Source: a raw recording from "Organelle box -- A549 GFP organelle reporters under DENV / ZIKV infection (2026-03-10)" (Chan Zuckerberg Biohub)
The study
Live A549 human lung adenocarcinoma cells, each well carrying one GFP-tagged organelle marker (NPM1, H2BC21, ACTB, SLC3A2 or G3BP1), were imaged in 3D every 6 hours on a spinning-disk confocal in two uninfected wells, a dengue virus well and a Zika virus well.

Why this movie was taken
It is one field of many in a collection that follows organelle markers and label-free cell appearance over time with and without virus; nobody chose it for what it shows. This is the dengue well, C2; 16 dengue fields were filmed with this marker. Left: GFP-tagged H2BC21, a chromatin marker, as a maximum projection that may not span the whole cell depth (gamma 0.7; the brightest parts can saturate). Right: label-free phase, one plane, reconstructed from brightfield. Scale 0.353 µm per pixel. Four frames, at 0, 6, 12 and 18 h after the first; filming began a few hours after virus was added, exact delay and dose not given. No channel reports which cells are infected. Cells can move, divide or detach unseen between frames. Bleaching, drift and focus are uncorrected. Fields of one well may overlap and are not independent replicates.

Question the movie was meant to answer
Do the number, shape, brightness or texture of the H2BC21-labelled chromatin, or the cells' appearance in phase, change over 18 h in the dengue well, and does any change differ from that in uninfected or Zika wells?

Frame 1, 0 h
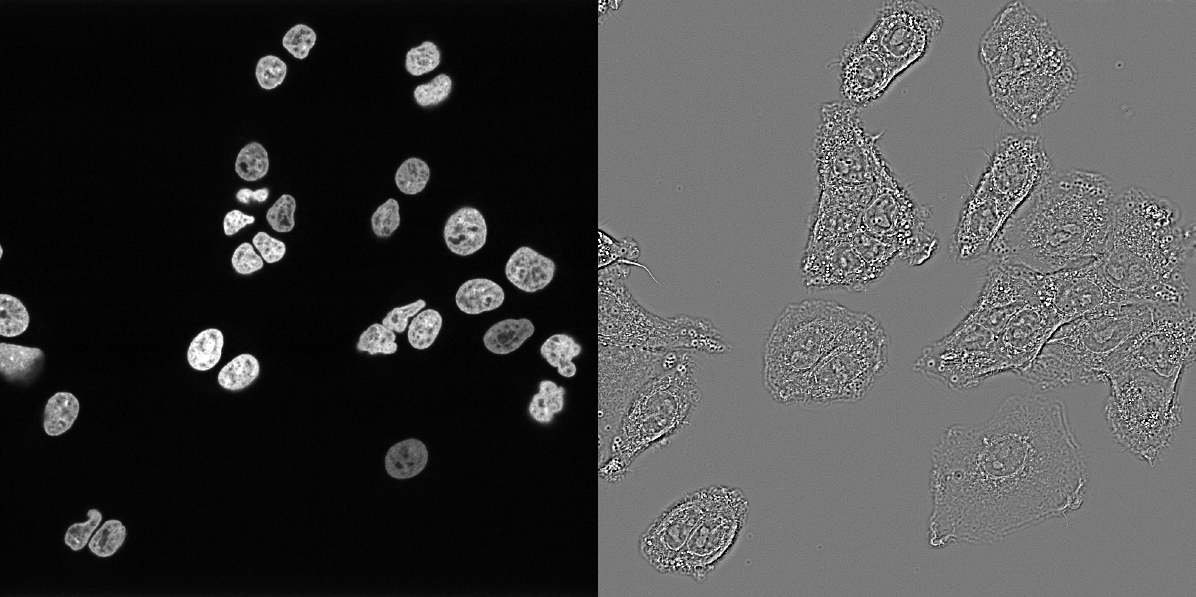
These A549 lung carcinoma cells carry H2BC21-GFP, a core histone built into nucleosomes, so its signal maps DNA packing: compact chromatin is bright, and nucleoli, poor in histone, appear as dark holes. Dengue virus copies its RNA on remodelled ER membranes in the cytoplasm, so any chromatin change would probably be indirect, through stress, cell-cycle or death signalling. In other work, however, its capsid protein also enters the nucleus and binds histones. The experiment asks whether chromatin or cell form shifts as infection proceeds.

Hours after virus addition, the population looks adherent and mostly in interphase. Roughly thirty nuclei show fine mottled chromatin with dark nucleolar gaps, and the cells lie spread in small islands with granular cytoplasm and thin margins. Several nuclei sit in close pairs, probably daughters of recent divisions, or two nuclei in one cell. Nuclear brightness differs between cells, which may reflect reporter level, DNA content or compaction; a broadly spread solitary cell has one of the dimmest. Lobed and tailed nuclei are already present, as is one small, bright, dumbbell-shaped nucleus beside a compact tapered one. That dumbbell could be a constricted nucleus, an abnormal division product or early condensation. Such irregularity is common in cancer lines, so it cannot be credited to dengue.

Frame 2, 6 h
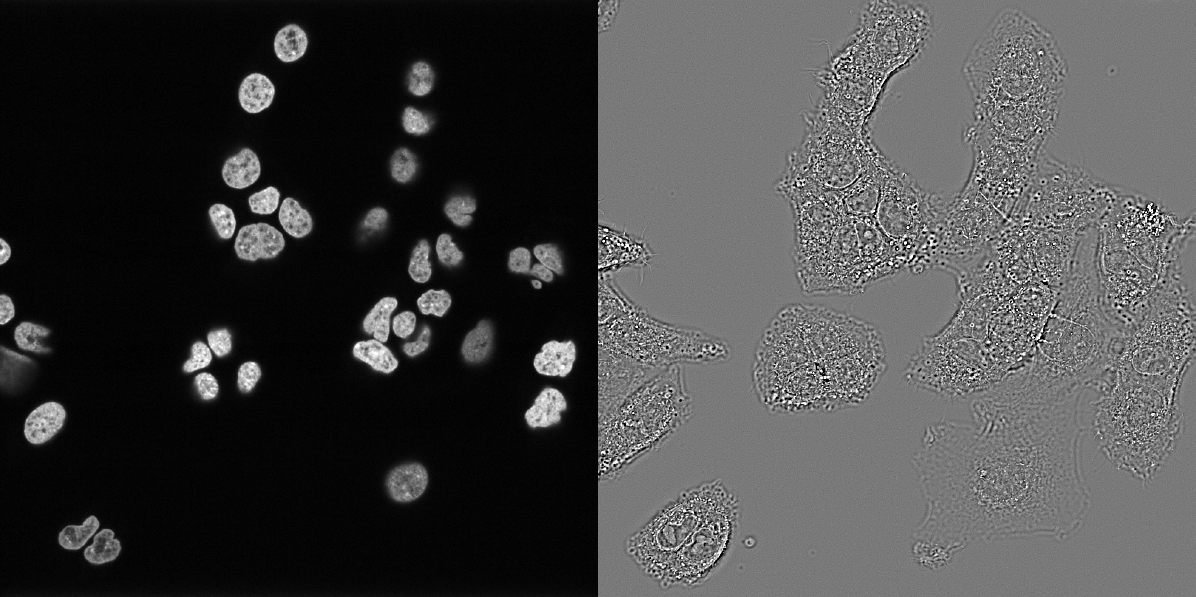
The population has kept cycling: labelled nuclei rise from about thirty to the high thirties. The clearest case is the isolated island, where two large nuclei have become four smaller ones within the same outline, so both sister cells probably divided close together in time, mitosis itself falling between frames. Some large nuclei in the right-hand island have likewise given way to smaller ones. Near the right margin, a large nucleus already creased by internal seams is replaced by three unequal nuclei with a tiny fragment. That suggests faulty chromosome segregation, or a lobed nucleus coming apart, with a micronucleus; such nuclei are common in cancer lines and not specific to dengue.

The bright dumbbell is gone, but its group has lost no nucleus. The dumbbell and its tapered neighbour (about 75 and 85 µm²) are most simply matched by two separate, larger nuclei (about 105 and 115 µm²) with mottled interphase chromatin. They were probably fresh sisters decondensing and growing in early G1, which weakens the early-death reading. The broad bilobed shape below them is the earlier close pair pressed together: phase shows a sharp straight boundary between two nuclei, so this is probably a binucleate cell or two tightly apposed sisters.

Several upper-right nuclei look dim and blurred, probably from focus or depth rather than histone loss. Cells remain spread and islands have joined, with no widespread rounding or condensation to suggest virus-induced death.

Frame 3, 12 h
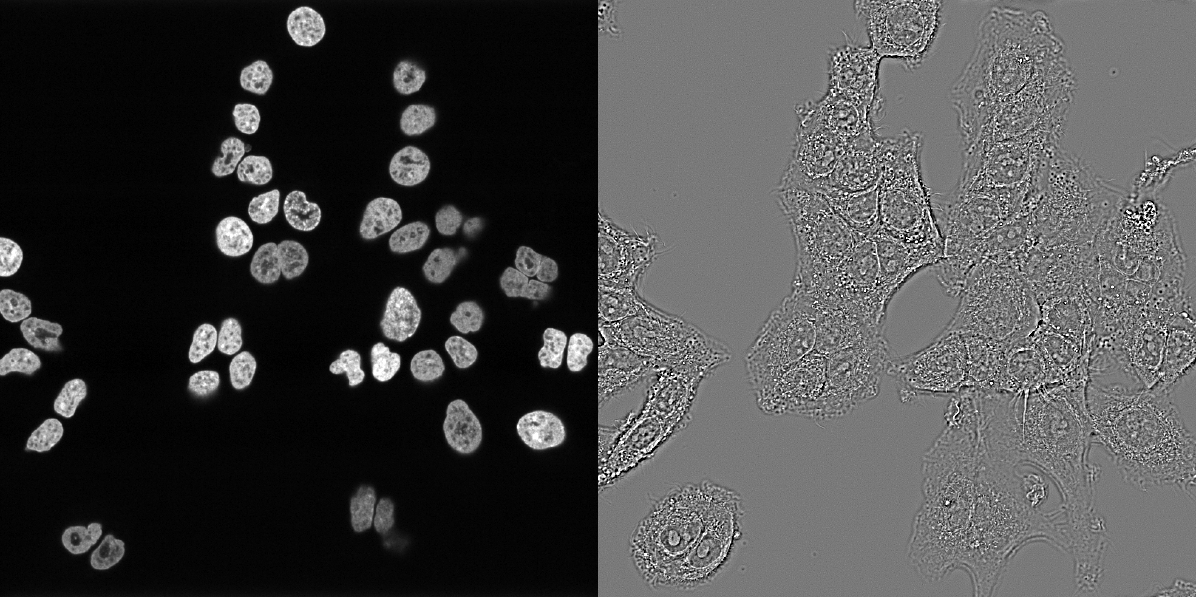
The population is still proliferating: labelled nuclei rise from the high thirties to about forty-six. Two large nuclei in the upper strand have given way to four smaller ones, one in the left-hand island to two, and a lobed nucleus at the right margin to a close pair. The broadly spread solitary cell probably divided too, its single dim nucleus replaced by two or three small ones. The four daughters from the earlier paired division have grown from about 95 to 115 µm², as expected in G1, and their island now touches its neighbour.

Most chromatin keeps an interphase pattern, but one kidney-shaped nucleus has coarse bright clumps and a sharp rim, and a large one is densely speckled. These could be nearing prophase; stress cannot be excluded. The two abutting nuclei remain pressed together and undivided. The unequal cluster near the right margin has become four abutting lobes with interphase chromatin, so the abnormal nuclei have persisted for at least six hours in a cell that stays flat. Most of the dim upper-right nuclei are sharp again, supporting a focus explanation.

A beaded, vesicle-filled strand without clear histone signal now reaches this multilobed cell from the field edge. It is thicker than the thin process seen there at 6 h, and the refractile vesicle mass at its base was present from the first frame. It is therefore probably a cell process or retraction fibre, not fresh death debris, and gives no evidence of a dengue effect.

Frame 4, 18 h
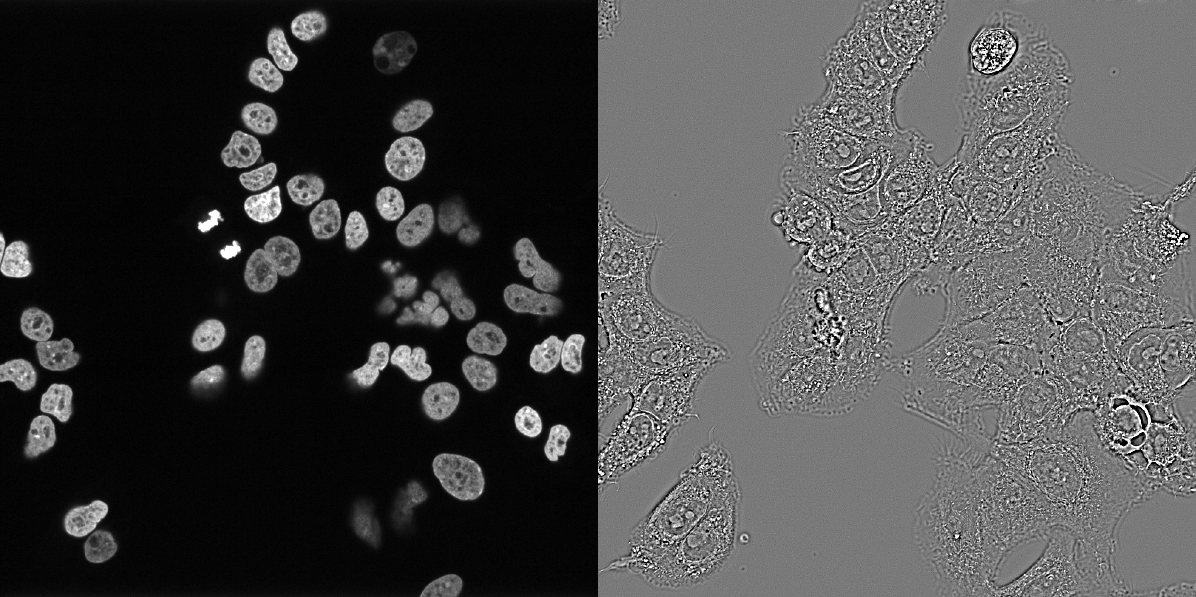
The population is still dividing, but some cells now also die or divide badly. Mitosis is caught directly: two compact, intensely bright chromatin masses lie where one large nucleus was, each in a small rounded cell, so sister chromatids have probably just separated (late anaphase or telophase). Single nuclei at the top of the left strand and in the right strand have each become two, and the kidney-shaped nucleus is replaced by two smooth ones, supporting prophase. Near the lower right, a bright nucleus has given way to two smaller interphase ones, probably daughters; clear, sharply bounded spaces wrap one of them, either vacuoles, blebs or gaps between rounded cells.

The large speckled nucleus has become unequal lobes and fragments in two groups, perhaps one per daughter. Their chromatin is dim and mottled, not condensed, and the cell layer stays flat, favouring faulty mitosis with micronucleation over apoptosis. The multilobed cell near the right margin survives.

The top cell of the right strand has rounded up and is probably dying. Its histone signal, about a third of its earlier total, no longer outlines a nucleus: it fills the whole granular body around empty vacuole-like voids, with a few brighter clumps. The nucleus has therefore probably broken down and released histone. In the four-nucleus island, refractile debris with little histone signal lies exactly where the fourth nucleus was, so that cell probably died. Most nuclei remain normal interphase. Fragmented nuclei also appear in an uninfected field of this experiment, and infected cells are not identified, so none of this can be credited to dengue.

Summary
H2BC21-GFP sits in nucleosomes, so its brightness reports DNA amount and packing as well as reporter level. Dengue copies its RNA in the cytoplasm, so any chromatin response would probably arise through stress, cell-cycle or death signalling. These A549 cells mainly kept cycling: labelled nuclei rose from about thirty at 0 h to the high thirties at 6 h, about forty-six at 12 h and roughly fifty at 18 h, counting a fragmented cluster as one. By 6 h, two large nuclei in the isolated island had become four small ones, which enlarged by 12 h, consistent with G1 growth. At 18 h, two compact, intensely bright masses in small rounded cells caught division directly, at late anaphase or telophase. The growing islands merged. Irregular nuclei were present from the start; one multilobed cell persisted from 6 h to 18 h. By 18 h, a second nucleus had fragmented, probably in a failed mitosis, one rounded cell was probably dying with its histone spread through the body, and one island cell was probably lost to debris.

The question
Individual cells change, but no field-wide difference from controls was found. Nuclear number rises about 1.7-fold, mainly through division, although movement across the field edge could contribute. The same automatic count rises about 1.4- to 1.7-fold in three uninfected fields and one Zika field, and 1.3-fold in another dengue field. Median chromatin texture stays flat here and within the range of those fields, although the same measure clearly picks out prophase nuclei. Median nuclear brightness falls by about a quarter here, but it also falls in the uninfected fields, which fits bleaching or focus. In phase, cells crowd together but mostly stay flat, with little rounding before 18 h; the vesicle mass at the right margin was there from the start. Mitosis, multilobed or fragmented nuclei and vacuolated cells all occur in uninfected fields too. A rare or small dengue effect could still be missed: only a few fields were compared, and infected cells are not identified.

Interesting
First, a large speckled nucleus at 12 h is replaced at 18 h by dim, unequal lobes in two groups. The neighbouring nuclei can all be matched between frames and the lobes hold roughly 70% of its histone signal, so I am fairly sure of the parent. This could be multipolar or missegregating mitosis, or mitotic slippage. An uninfected field shows a similar event. Imaging every few minutes, with lamin and centromere markers, would test it; comparing frequency across wells would test a viral link.

Second, paired nuclei divided within the same interval, in the island by 6 h and probably in the upper strand by 12 h. Sisters may inherit cell-cycle timing, or some pairs may share one cytoplasm. Another pair stayed pressed together and undivided throughout. The shared interval is fairly clear, the cause is not. Lineage tracking with a membrane marker and FUCCI would separate these.

Third, the rounded cell at 18 h has histone signal throughout its body, around voids, rather than the condensed chromatin of classic apoptosis. This may be lytic or vacuolating death with nuclear breakdown, or late apoptosis, its few bright clumps being remnants. I am fairly sure of the spread signal, unsure of the death route, and saw no clear counterpart in three uninfected fields, though one cell proves little. Full z-stacks, propidium iodide, a caspase reporter and dengue NS3 staining would help.

